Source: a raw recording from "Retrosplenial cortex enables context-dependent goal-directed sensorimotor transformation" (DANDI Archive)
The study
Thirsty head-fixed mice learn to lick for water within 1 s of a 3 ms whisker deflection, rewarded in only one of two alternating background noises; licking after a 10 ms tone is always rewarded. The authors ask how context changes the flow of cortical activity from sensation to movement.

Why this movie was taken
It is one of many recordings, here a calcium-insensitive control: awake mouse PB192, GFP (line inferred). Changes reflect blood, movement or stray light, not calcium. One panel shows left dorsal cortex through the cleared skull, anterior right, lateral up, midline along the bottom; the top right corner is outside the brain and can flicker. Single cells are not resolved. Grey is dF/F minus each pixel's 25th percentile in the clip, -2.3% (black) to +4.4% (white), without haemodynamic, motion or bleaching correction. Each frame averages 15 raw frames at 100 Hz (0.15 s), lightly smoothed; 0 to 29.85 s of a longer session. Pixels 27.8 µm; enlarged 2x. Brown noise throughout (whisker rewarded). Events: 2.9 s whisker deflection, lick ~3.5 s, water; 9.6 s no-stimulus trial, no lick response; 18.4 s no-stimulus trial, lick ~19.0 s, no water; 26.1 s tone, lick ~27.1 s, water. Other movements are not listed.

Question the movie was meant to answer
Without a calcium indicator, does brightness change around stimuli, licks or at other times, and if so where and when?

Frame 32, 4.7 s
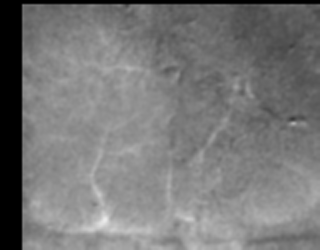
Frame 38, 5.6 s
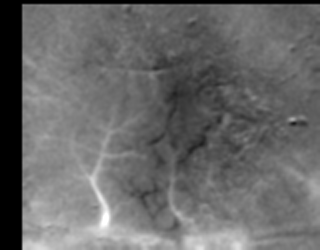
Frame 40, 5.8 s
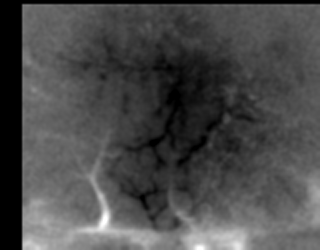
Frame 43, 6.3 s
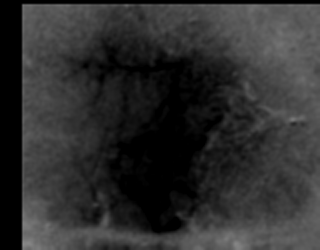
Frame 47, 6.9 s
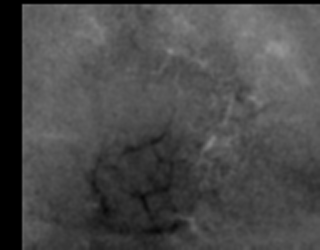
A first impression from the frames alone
The large arterial darkening surges as the veins lose their brightness, so release of pressure may drive part of it. Frames: the oblique artery darkens while the veins are still bright (5.3-5.6 and 28.1-28.8 s), but the network surges as the posterior vein and sinus fade (5.6-6.3 and 28.8-29.3 s). One 0.15 s step at 28.8-28.9 s is very large. Knowledge: arteriolar smooth muscle normally relaxes over hundreds of milliseconds to seconds. Inference: a slow active dilation may be followed by fast passive filling when bracing ends and intracranial pressure falls. This would explain why the response is strong only after the two long braces, without invoking reward. Refocusing as the brain settles is the main rival.

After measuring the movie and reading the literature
Sudden artery darkening is mostly shared with tissue
In three mice whose brain glow does not report nerve activity, the sudden darkening of surface arteries after licking was mostly a darkening shared with the tissue beside them, with no consistent timing relative to the veins, so these movies do not show that released pressure suddenly fills the arteries.

No pressure, muscle or vessel-diameter recording accompanies these movies, so the proposed cause, passive arterial filling when bracing ends, cannot be tested directly. What can be tested is whether the surge is arterial, and whether it follows the veins.

It is mostly not arterial. Between 28.80 and 28.95 s arteries lost 1.11 points, adjacent tissue 1.03, vein 1.01 and anterior cortex 1.08, though posterior cortex only 0.23. Three arterial branches, measured against their own flanks, moved 0.07-0.17, near their preceding average; an artificial drop of 0.25 was recovered. Across the five of seven events usable without heavy clipping, the arteries' own contrast made up 12-22% of their fall. Flank tissue may carry scattered arterial absorption, so this share could be understated.

Arterial darkening is not simply steady. It sped up in two of those five, including the first event in the finding, and slowed in three. In that first event the medial branch sped up while the mid vein was gaining contrast, the opposite of release, and the veins' own contrast fell only after the tissue surge.

Timing against the veins is mixed. In seven lick events from three GFP mice, venous fading and tissue surge coincide within 0.15 s in four. In two, veins led by 0.60-0.75 s while tissue first brightened. In one, the surge led. Arterial onset preceded vein release in six of seven by one measure and five of seven by another. In the two events where veins led, arteries began to darken at or after the vein fall, which favours a release trigger; in one of them a position snap confounds it. Onset did not track release (rho -0.04), but seven events is a weak test. A main-movie unrewarded lick showed brighter veins without the dark surge, whereas two unrewarded licks in PB193 showed it.

Processing does not create the time course, because the subtracted percentile is constant per pixel. Averaging limits timing to 0.15 s and clipping fuses the late network. Frames at similar marker position still show the tissue fall, but focus was not measured.

The best account is arterial dilation plus a broad, uneven blood-volume rise; that it is active is inferred. Venous loss before arterial gain is already reported during locomotion (PMC11931294), and GFP brightness changing with vessel dilation is known (PMC12119086). The source paper uses GFP mice only as a control in the passages I read. What is left as new is the lick setting and this small timing comparison. A pressure contribution remains possible; an artery-specific release surge is not supported.

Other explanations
PASSIVE FILLING ON RELEASE, about 15%. For: vein fall and surge within 0.15 s in 4 of 7; arterial onset at or after vein fall in 2 of 7 (in PB201 arterial contrast steps -0.44 in the vein-loss frame). Against: in those same 2, flank tissue brightened 0.40 over the vein-fall window and surged 0.60-0.75 s later; in 1 the surge came first; onset did not track release (rho -0.04; half-fall rho 0.25; n=7). Vein-fall start and surge time correlate positively but not significantly (rho 0.61, p 0.15). Surge scatter from lick (SD 0.33 s) versus from vein fall (SD 0.47 s) is not separable at n=7.
MOVEMENT OR REFOCUS, about 15%. For: relief patterns, marker changes, and PB201's vein loss and arterial step at a position snap. Against: arteries darken while veins brighten, and matched-position frames still show the fall. No axial focus measure was available.
SYSTEMIC PRESSURE OR HEART-RATE CHANGE, about 10% as the main cause: could produce the shared fall; untested.
WATER ONLY: not needed; PB193 showed strong darkening after 2 of 2 measured unrewarded licks, though the main movie's 19.0 s unrewarded lick lacked it.

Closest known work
PMC11931294 (Eyre 2025, passages opened) is nearest: in awake mice, locomotion gives a fast HbT decrease in large draining veins, earlier than the pial-artery HbT increase. Same: venous loss before arterial gain. Different: locomotion and reflectance, no test of release. It cites Gao and Drew for intracranial pressure, dural constriction and pial dilation (seen only through this paper). PMC12119086 (passages opened): GFP brightness changes with vessel dilation in awake mice; no vein-release timing. PMC7481125 (abstract only): stimulus-evoked dilation spreads back to pial arteries. PMC4163977 and PMC3966248 (abstracts only): human Valsalva flow and pressure. Left as new: only the lick-bout setting and the relative timing in 7 events. No paper found in my keyword searches shows passive pial-arterial filling after brace release in mice.

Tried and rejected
My first summary said the arteries darken steadily and never accelerate; narrowed, because 2 of 5 usable events, including the first one in the finding, do speed up. Raw arterial brightness rejected as a measure of arterial filling. Artery contrast after frames 41/196 rejected as clipped. PB193's first flank pick fell before the lick; redone in a check. Early vessel masks replaced. PB201's one-frame arterial step coincides with a position snap, so it is weak evidence for either side. Could the processing have produced it? The per-pixel percentile is a constant offset and cannot create a time course; 0.15 s averaging limits timing and hides anything faster; clipping fuses the late network and fakes a recovery; the clip ends during the second surge; one 30 s clip a session is not a random sample. Brace duration and response size were not tested quantitatively.

